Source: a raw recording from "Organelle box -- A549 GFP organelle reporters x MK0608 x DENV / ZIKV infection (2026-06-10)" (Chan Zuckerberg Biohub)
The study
Live human lung adenocarcinoma A549 cells, each well carrying one GFP organelle marker and one mCherry virus reporter, are imaged with or without dengue or Zika virus, plus MK-0608 (an inhibitor of viral genome replication) or its solvent DMSO.

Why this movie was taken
It is one of nine fields of an uninfected well given 30 µM MK-0608, a control for drug without virus; companion wells are uninfected with DMSO, or dengue-infected with either. It was not chosen for what it shows. Top left: GFP-TOMM20, mitochondrial outer membrane. Top right: label-free phase, one plane. Bottom left: mCherry pAL40, dengue sensor; from general knowledge, such sensors are anchored in the endoplasmic reticulum and move into the nucleus once cut by viral protease. Bottom right: merge, GFP green, mCherry magenta. Four spinning-disk frames at 0, 6, 12 and 18 h after the first; 0.352 µm per pixel. Drug timing is not given. GFP is a maximum projection that may miss part of the cell depth. Fluorescence is reduced in size, at gamma 0.7 and fixed contrast; the brightest parts can saturate. Bleaching, drift and focus are uncorrected; cells can move, divide or detach unseen between frames. Fields may overlap.

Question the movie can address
What do the mitochondria, the sensor and the cells look like over 18 h with drug but no virus, and does anything change?

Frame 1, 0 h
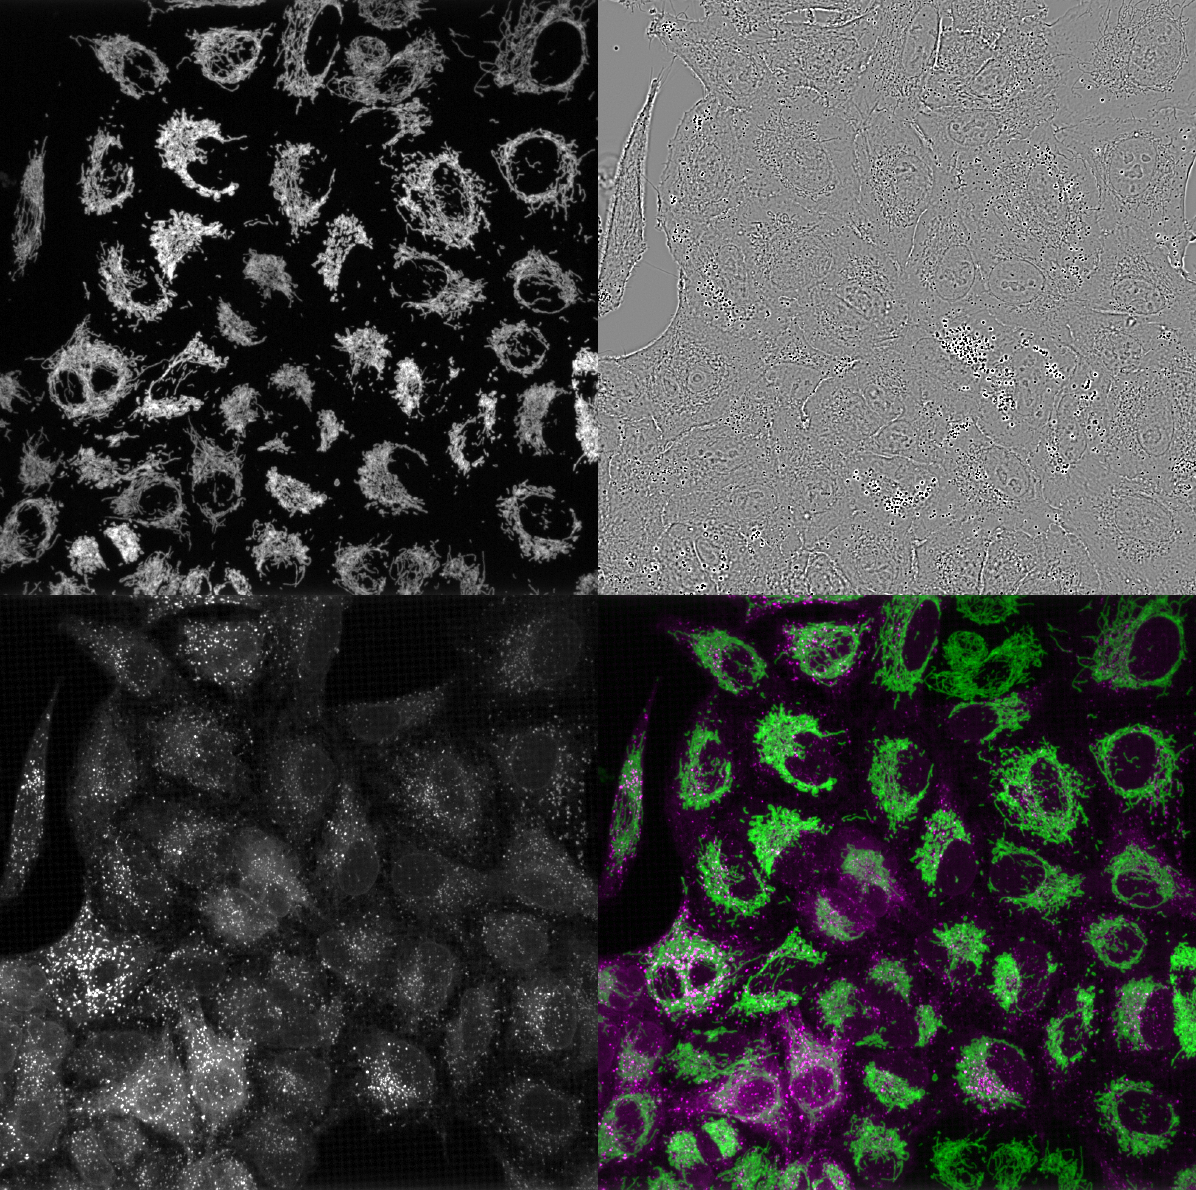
These A549 cells form a nearly closed epithelial sheet, with a spindle-shaped cell inside a gap. TOMM20, part of the outer-membrane import complex, outlines mitochondria that normally fuse, divide and travel along microtubules. The dengue sensor should stay out of the nucleus while no viral protease is present to cut it; a similar ER-anchored reporter works this way [PMC9640912]. MK-0608 is a nucleoside analogue aimed at the viral RNA polymerase; some related 2'-C-methyl nucleotides are also used, and stop RNA chains, in the human mitochondrial RNA polymerase [PMC3499576], so a drug-only well tests for host effects as well as for sensor background.

At this point most cells keep tubular mitochondria gathered around the nucleus as rings or one-sided crescents, while some hold shorter, thicker pieces, so fission-fusion balance or depth captured varies between neighbours. One cell's network wraps two nucleus-sized spaces, suggesting it is binucleate; two compact masses facing each other near the lower edge may be recent daughters. The sensor varies widely in level and sits in cytoplasmic puncta over a diffuse signal. Several nuclei already show as faint discs, some with a thin rim, usually dimmer than their own cytoplasm: the rim fits nuclear-envelope anchoring, the disc is probably free mCherry or out-of-focus cytoplasm. The puncta are probably mCherry surviving in lysosomes, rather than ER. Phase shows intact nuclei with nucleoli and, in some cells, clusters of refractile granules, possibly lipid droplets or vacuoles. One starting frame cannot assign any of this to drug.

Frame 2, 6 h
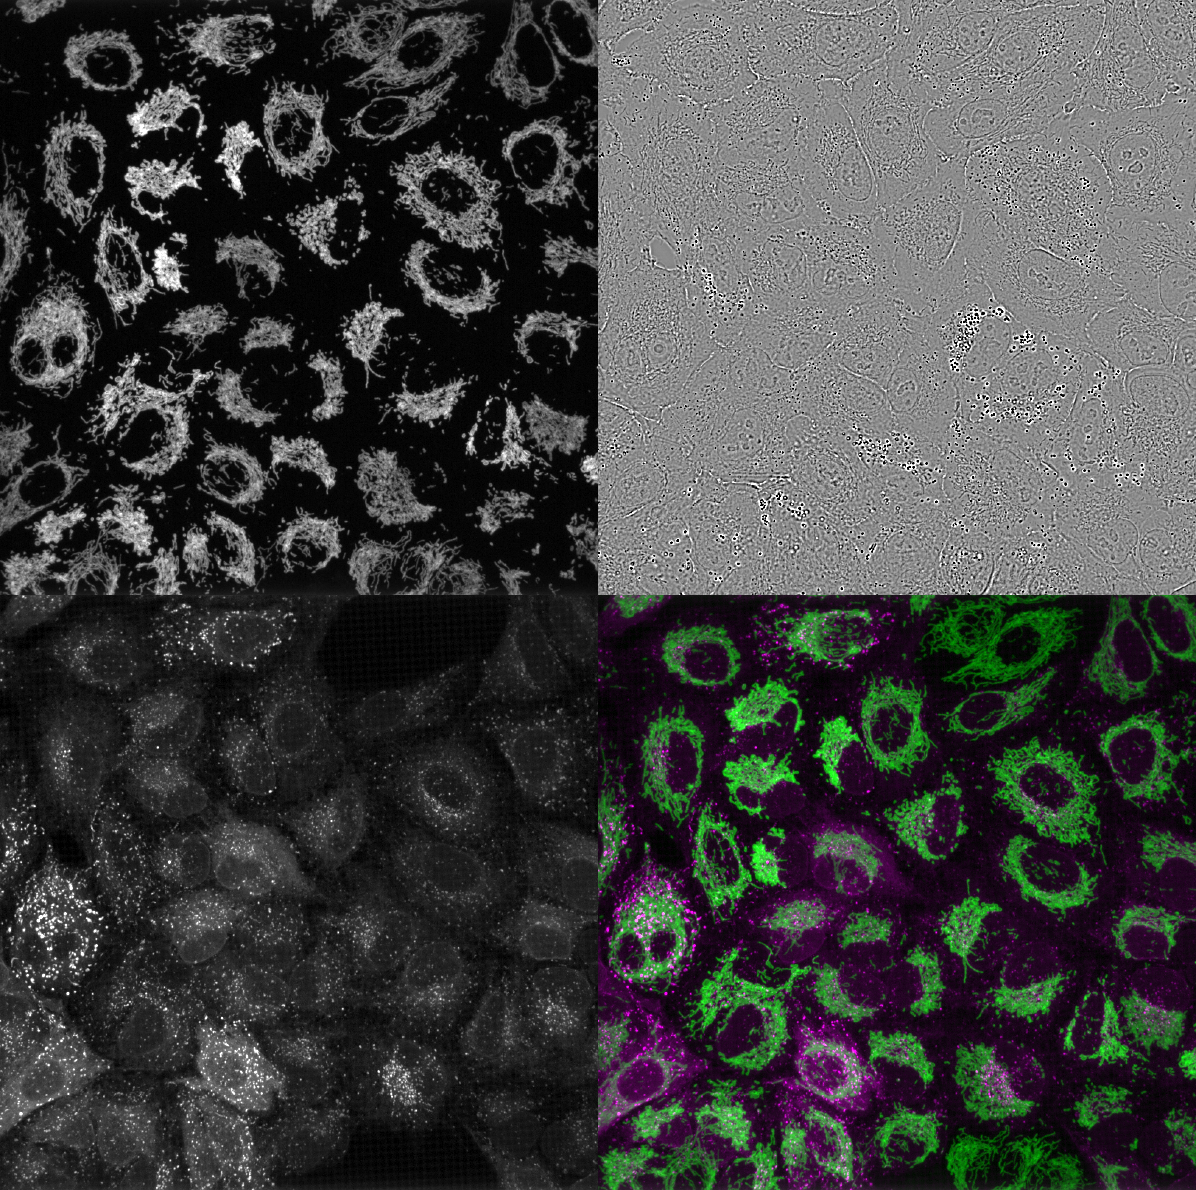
The sheet is closing its gap: neighbouring cells have moved and spread into the bare area, which was over 1,000 µm² and is now reduced to two small openings in phase, one beside the binucleate cell and one near the corner of the field. This probably reflects lamellipodial crawling into free space, so drug-treated cells still migrate. The binucleate cell has shifted toward the former gap with its two nuclei still paired, supporting that reading, and its mitochondria now mass on one side of them. The two compact facing masses seem to have moved apart and loosened, as spreading daughters would, though identity across 6 h is uncertain.

Mitochondria have been rearranged around nuclei within cells, yet tubules persist and no sheet-wide fragmentation appears. The sensor stays mostly cytoplasmic and punctate, its nuclei again only faint rimmed discs, as expected without viral protease; the binucleate cell's puncta look coarser, perhaps from lysosomal accumulation. Some cells with long, thin mitochondria carry almost no sensor, so its absence there cannot report protease activity. Granule clusters persist among intact nuclei, arguing against acute toxicity.

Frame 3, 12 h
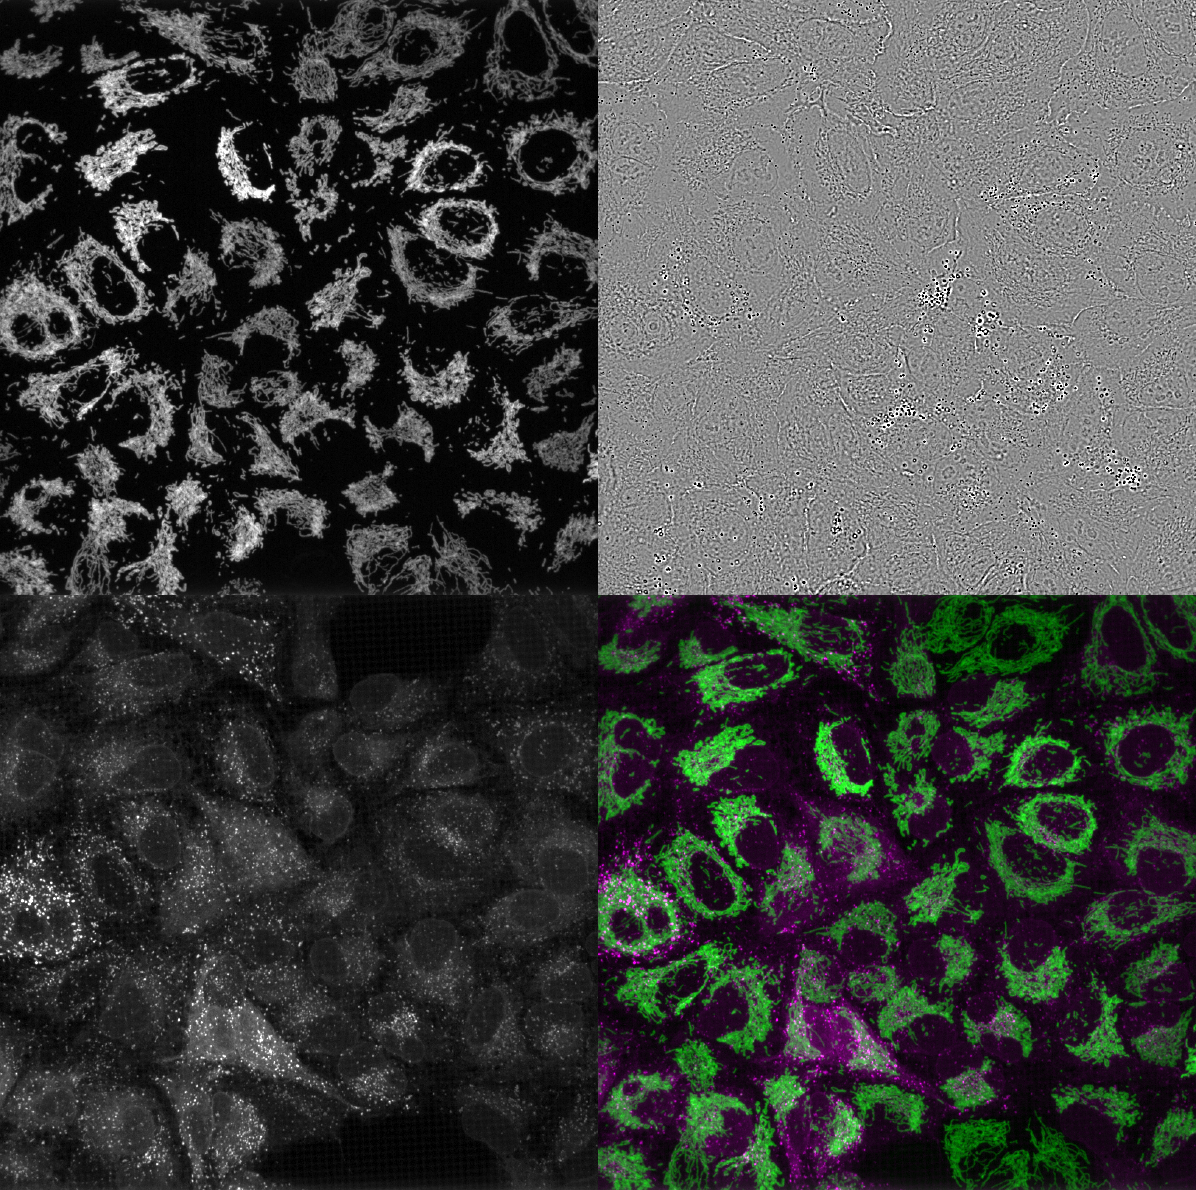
The sheet has become confluent and probably more crowded. Neighbouring cells have covered the last small openings in phase, and the field holds more, smaller mitochondrial clusters, especially in its middle. Division is a likely contributor: where one large cell had a broad ring of mitochondria among refractile granules, two smaller rings now abut with granules between them. Nearby, where one cell kept short mitochondria beside a single nucleus, there are now smaller cells with short mitochondria and small nuclei, though migration or overlap could produce the same patterns. The binucleate cell has not visibly divided; its nuclei remain paired.

The strongly sensor-positive cell was compact, with one nucleus inside one mitochondrial ring. Its place is now taken by a sensor-rich angular body with two nuclear shadows and a separate filamentous mitochondrial mass outside each, one side drawn into a long process. This is probably two spreading daughters, although a sensor-rich neighbour could have moved in or one cell could have become binucleate.

Tubular mitochondria persist through this remodelling, with no sheet-wide fragmentation, and the long-filament, sensor-poor cells keep their distinct state. The sensor remains punctate and cytoplasmic with faint nuclear discs and rims as before, but its puncta have dimmed, standing roughly a quarter less above their surroundings than at the start while TOMM20 holds its level. Bleaching, dilution by division or lysosomal turnover could each do this.

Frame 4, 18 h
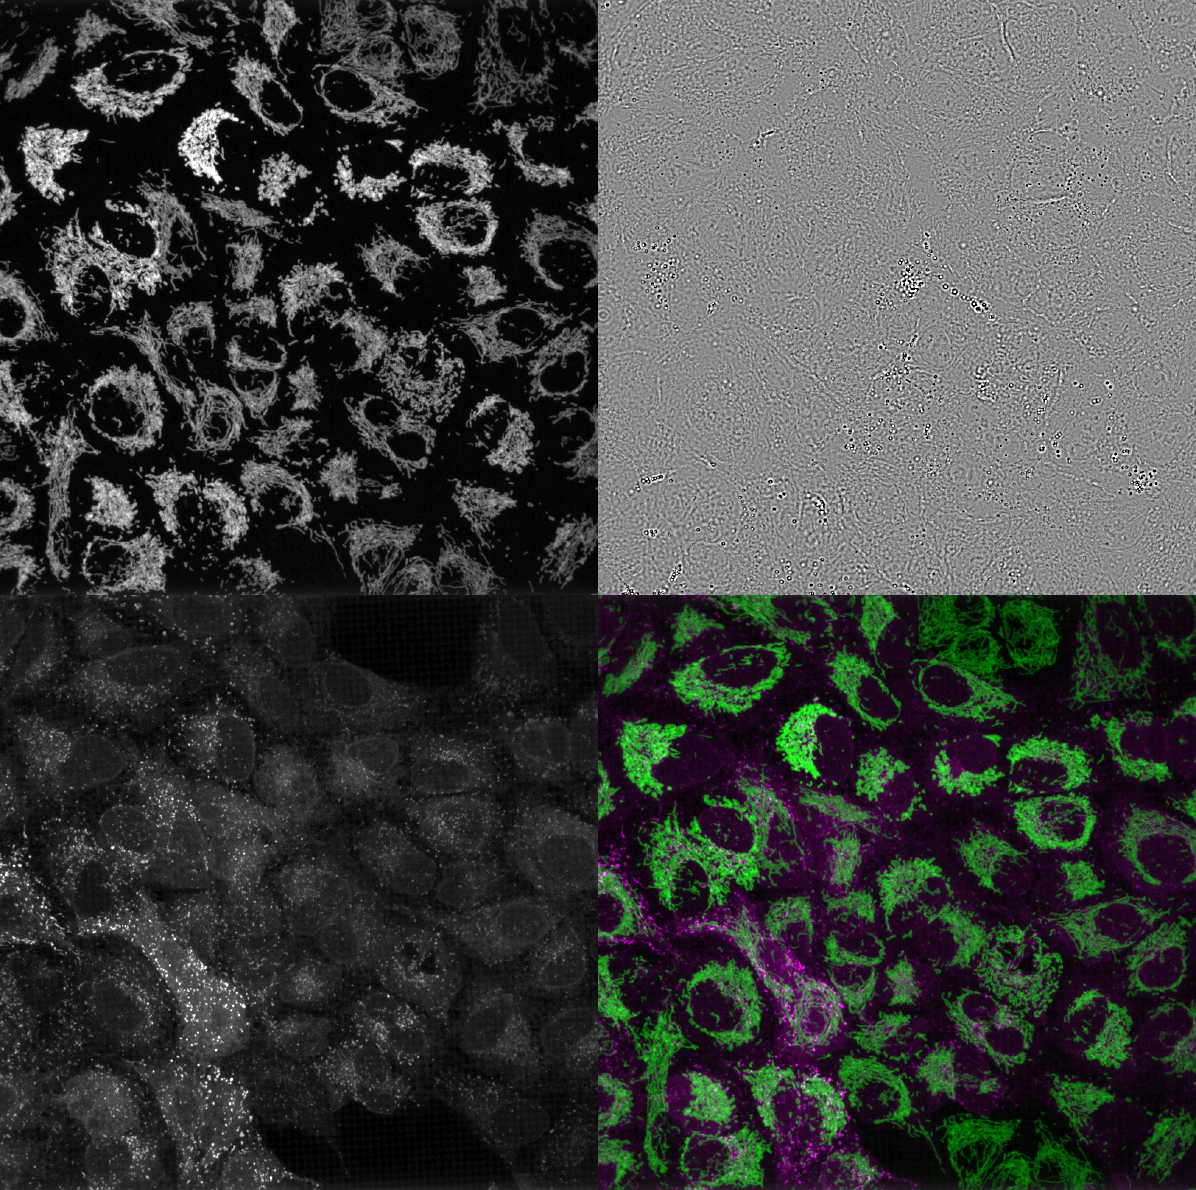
The confluent sheet keeps rearranging: cells still change shape and exchange neighbours. The sensor-rich body still holds two nuclear shadows. Filamentous mitochondria run along one, in a part stretched into a long process, and circle the other in a more compact part, as if two probable daughters were spreading differently with their microtubules. The binucleate cell has apparently moved partly out of the field, so its fate is unknown.

Mitochondria stay mostly tubular. The two abutting rings thought to be daughters remain together. Two separated neighbours with short, rounded pieces lie near where cells with short mitochondria lay at 6 and 12 h, so this is probably a persistent state of those cells rather than new fission. Another cell has lost its distinct, rimmed nuclear disc: its mitochondria are short and dispersed all round, and irregular sensor-free zones lie at its centre. It is probably in mitosis, when mitochondria normally fragment [PMC8595210] and chromosomes exclude the cytoplasmic sensor; vacuoles are an alternative. Rounded cells in the uninfected DMSO well show a similar arrangement.

The sensor remains mainly cytoplasmic, with faint nuclear discs and thin rims, and its puncta are dimmer again, about a third below the start in contrast. Granule clusters look sparser, but phase detail is lost across the whole field, so focus probably explains much of this. No widespread rounding or loss suggests toxicity by 18 h.

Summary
These A549 cells act as a living epithelial sheet that fills free space while each cell keeps rearranging its organelles. At 0 h a bare gap of over 1,000 µm² bordered the sheet. By 6 h neighbouring cells had nearly covered it, leaving two small openings, and by 12 h it was closed, probably by crawling and spreading, with division a likely contributor. TOMM20 shows mitochondria mostly as tubules gathered in rings or crescents around nuclei, and their arrangement changed as cells moved, probably along microtubules. A few cells held shorter, rounder pieces, some from the start. The sensor stayed mainly cytoplasmic and punctate, with faint nuclear discs and thin rims at all four times, fitting an ER-anchored reporter with no viral protease to cut it, but its puncta dimmed steadily. A sensor-rich cell with one nucleus at 6 h was replaced by a sensor-rich body with two nuclei at 12 and 18 h, probably two daughters. The binucleate cell remained paired and undivided in the sampled frames through 12 h, then lay partly outside the field. No widespread rounding or cell loss appeared.

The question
Partly answered. With drug and no virus, cells stay attached, move, close their gap and probably divide. Most mitochondria remain tubular in all four frames, with no sheet-wide fragmentation. The sensor shows no strong nuclear accumulation; a dengue-infected DMSO field, by contrast, has many brightly filled nuclei from 6 h, so the faint discs here are background. Two uninfected DMSO fields also close gaps, keep mostly tubular mitochondria and show no comparable nuclear filling, so these features give no sign of a drug effect. One well per condition and unknown drug timing still prevent attributing smaller differences to drug. Granules look sparser at 18 h, but phase detail fell then in all three fields examined from this well, so that decline cannot be trusted. Four frames also miss most divisions, fast mitochondrial dynamics and loss of respiratory function.

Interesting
First, groups of cells with almost no sensor carry long, thin mitochondria at all four times; in the upper group TOMM20 is about 30% dimmer than elsewhere. They could be related cells with low reporter expression, and high TOMM20 or sensor levels might shorten mitochondria elsewhere. The association is fairly clear, the cause unknown. Sort cells by expression and compare mitochondrial lengths with unmodified A549 cells.

Second, at 18 h one cell has dispersed, short mitochondria, no distinct nuclear disc and central sensor-free zones. It is probably in mitosis, since rounded cells in the DMSO well look similar; vacuoles with stress-driven fission are less likely but possible. Add a DNA dye and image every few minutes, with and without drug.

Third, sensor puncta lose about 35% of their contrast over 18 h while TOMM20 keeps its level. Two other fields of this well lose 27 to 28% and two DMSO fields 18 to 19%. Bleaching, focus, dilution by division or lysosomal clearance could act in both wells; a slower supply of reporter with drug is a guess. The fall is clear, the drug link weak because fields of one well are not replicates. Repeat across wells with focus stacks, an unilluminated control area and a lysosome dye.

